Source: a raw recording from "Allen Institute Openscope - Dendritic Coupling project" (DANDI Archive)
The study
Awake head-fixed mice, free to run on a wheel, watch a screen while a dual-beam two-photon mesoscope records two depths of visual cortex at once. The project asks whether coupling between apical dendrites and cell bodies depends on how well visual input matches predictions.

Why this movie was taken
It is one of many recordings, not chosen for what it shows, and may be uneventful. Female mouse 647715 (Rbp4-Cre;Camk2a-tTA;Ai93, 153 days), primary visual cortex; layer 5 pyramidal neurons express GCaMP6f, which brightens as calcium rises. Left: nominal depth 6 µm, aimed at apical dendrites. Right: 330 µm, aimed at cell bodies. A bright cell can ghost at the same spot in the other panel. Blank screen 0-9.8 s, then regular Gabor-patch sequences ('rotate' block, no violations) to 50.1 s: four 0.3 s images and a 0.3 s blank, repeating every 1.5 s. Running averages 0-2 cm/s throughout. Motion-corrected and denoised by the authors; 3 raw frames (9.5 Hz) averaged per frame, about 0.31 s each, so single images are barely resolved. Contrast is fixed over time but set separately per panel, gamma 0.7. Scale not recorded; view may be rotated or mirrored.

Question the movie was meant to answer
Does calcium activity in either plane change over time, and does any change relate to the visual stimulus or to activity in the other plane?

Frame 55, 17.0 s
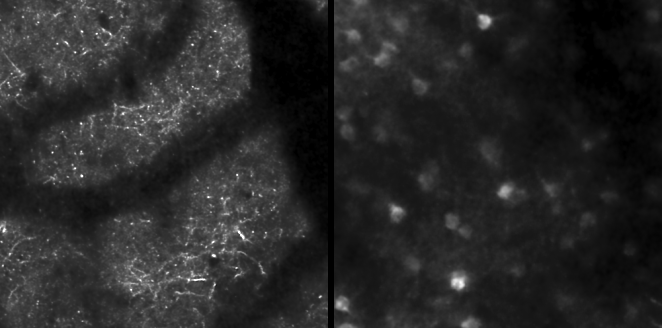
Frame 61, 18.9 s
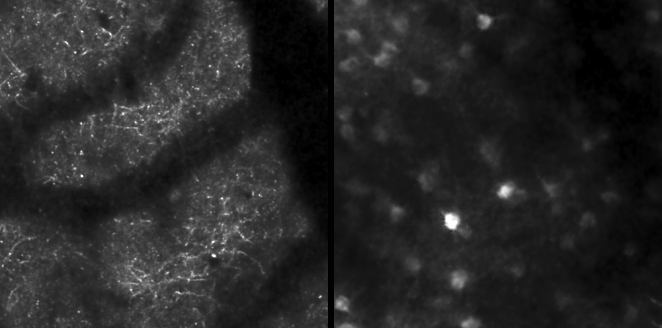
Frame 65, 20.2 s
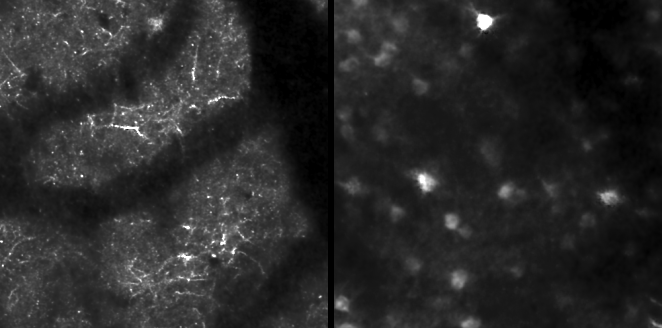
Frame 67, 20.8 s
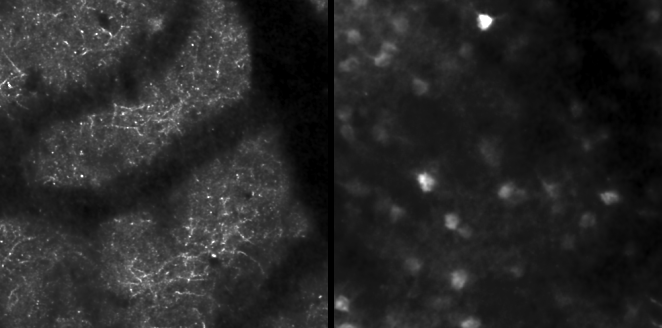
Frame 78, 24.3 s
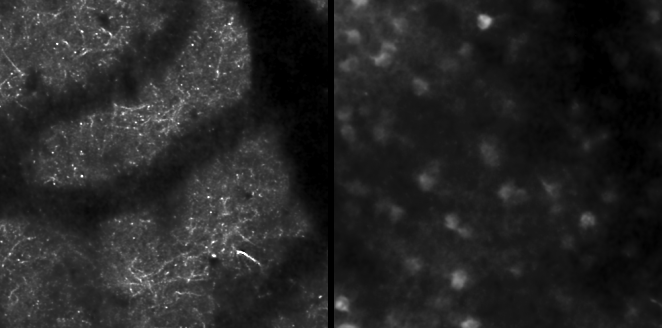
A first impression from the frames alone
Lower-island tuft segments and the left soma fire together twice and apart three times. Seen: several separated lower-island segments flare with the left soma at 17.0 s (the lower soma also fires then) and with the left soma at 32.2 s. The left soma fires without them at about 35.3 and 49.8 s. The segments flare strongly at 41.6-41.9 s while both candidate somata are silent. Established: other layer 5 recordings found tuft events almost always accompanied by somatic ones (cited in the notes). Inference: either the pairing is wrong and an unimaged neuron owns the segments, or one neuron shows both somatic bursts that fail to reach the tuft and a tuft event confined to the dendrite. The second would bear directly on the project's question about coupling.

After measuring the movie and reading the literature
Dendrite flares and a cell body, ownership untested
A group of dendrite branches and one cell body below them light up together in two of three strong branch flares but also flash apart, and since such overlap is not unusual when 32 cells are compared, they most likely, though unproven, belong to different neurons.

Two limits come first. Which soma owns the segments cannot be tested without a depth stack, and 50 s of a much longer session gives few events. What follows concerns one segment group and one soma in one movie.

Seen: in the layer 1 plane, six of six separated lower-island segments rise together in three of three strong events, at about 17.2, 32.0 and 41.9 s. The left soma joins two of these three. It also fires at 35.3 s and at the end of the clip with no response in any of the six segments, and it is flat at 41.9 s (-7 to -5 units, quiet sd 4.8) when the segments are brightest. A weaker segment event at 33.5 s, missed by the first reader, also lacks the soma. Motion, neuropil and crosstalk do not account for this. Averaging three raw frames limits timing to 0.3 s, so joint need not mean simultaneous. The authors' denoising could alter timing or hide a small rise. It is unlikely to create or erase responses of hundreds of units (inference). The excerpt (480 of 37456 raw frames) makes the ratios unstable.

Two of three is weak evidence for one neuron. Some deep source does as well in 20.5% of time shifts and 28% of random placements, rising to 30% and 45% with all four events. Sizes also disagree: the largest segment event has no somatic rise, and a large somatic event has no segment response. On another day the registered soma fired once without lower-island response, though the plane differs.

Several results go against me. Had the left soma been chosen beforehand, its overlap would occur in only 1.3% of shifts. No better owner was found. The event at 32 s was split from the others by factorisation and may mix neurons. The coupled comparison pair (r 0.87, three of three large events) was itself chosen because it matched.

The nearest opened paper traced layer 5 neurons in awake V1: almost all tuft events had a somatic partner, about 40% of somatic events faded before the tuft, and GCaMP6f overstates dendrite-to-soma loss. Given that, an unimaged soma is the likelier reason for an unpaired segment event. No paper for this dandiset was found.

I conclude that the flares are real and that a wrong pairing is most likely (about 85%, inferred). The decoupled-neuron reading stands at about 5-6% and remains untested. Nothing new is established.

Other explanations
1. One neuron (left soma) decoupled in both directions, about 6%. For: 2 of 3 strong events joint, p 0.013 if named in advance; somatic events that fail to reach the tuft are known; GCaMP6f can miss sparse somatic spikes. Against: the largest segment event has no somatic rise, which is rare in published V1 layer 5 data; selection among 32 cells.
2. Soma cut by the bottom edge of the deep panel, about 5%. For: local peaks at 103, 108 and 134, with aligned-peak null 0 of 149 shifts, tested only after it was seen. Against: under the same strict event rule as the other cells it has events only at 36, 46 and 108, joining 0 of 3 strong events and 1 of 4 in all; silent at 56; it follows a different bottom-edge tuft better (r 0.68 against 0.37).
3. Lower soma, about 2%. For: same-frame peak at 55. Against: joins 1 of 3 strong events.
4. Motion, crosstalk, saturation or denoising, about 2%. Against: flat controls, shifts at most 0.1 px, repeated multi-segment pattern. Denoising could alter timing or remove a small somatic rise; raw frames were not available to test this.

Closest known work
NEAREST: PMC6974354 (opened, passages read; V1 layer 5, awake). Same: transients shared across tuft branches; about 40% of somatic events do not reach the tuft. Different: it reconstructed each neuron from stacks, unmatched somatic events were mostly small, and almost all distal events had a proximal partner; it warns that GCaMP6f overestimates dendrite-to-soma attenuation. Left as new here: nothing established; only an unassigned segment group with one large event lacking a visible soma.
PMC10860604 (opened): same mouse line, separate recordings; reviews mixed coupling evidence; no paired events.
PMC10192216 (opened): data descriptor; no pairing.
PMC13537764 (opened): frontal layer 5 tuft and soma populations encode differently; no such traced-cell event in the passages read.

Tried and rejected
Whole-plane correlation map seeded by the segments: no deep source above the null. Factorising the shallow plane: first run failed on a library argument; in the rerun only 6 of 25 components had a soma strictly above the 95% shift null, several with a single event, so pairing is rarely demonstrable in either direction. A day-148 tuft of roughly similar layout: template match only 0.27, not claimed as the same neuron. Segments rising before the left soma at frame 102: the coupled comparison pair also shows a smaller lead, so it was not used. The bottom-edge soma as owner: fails under the common event rule.

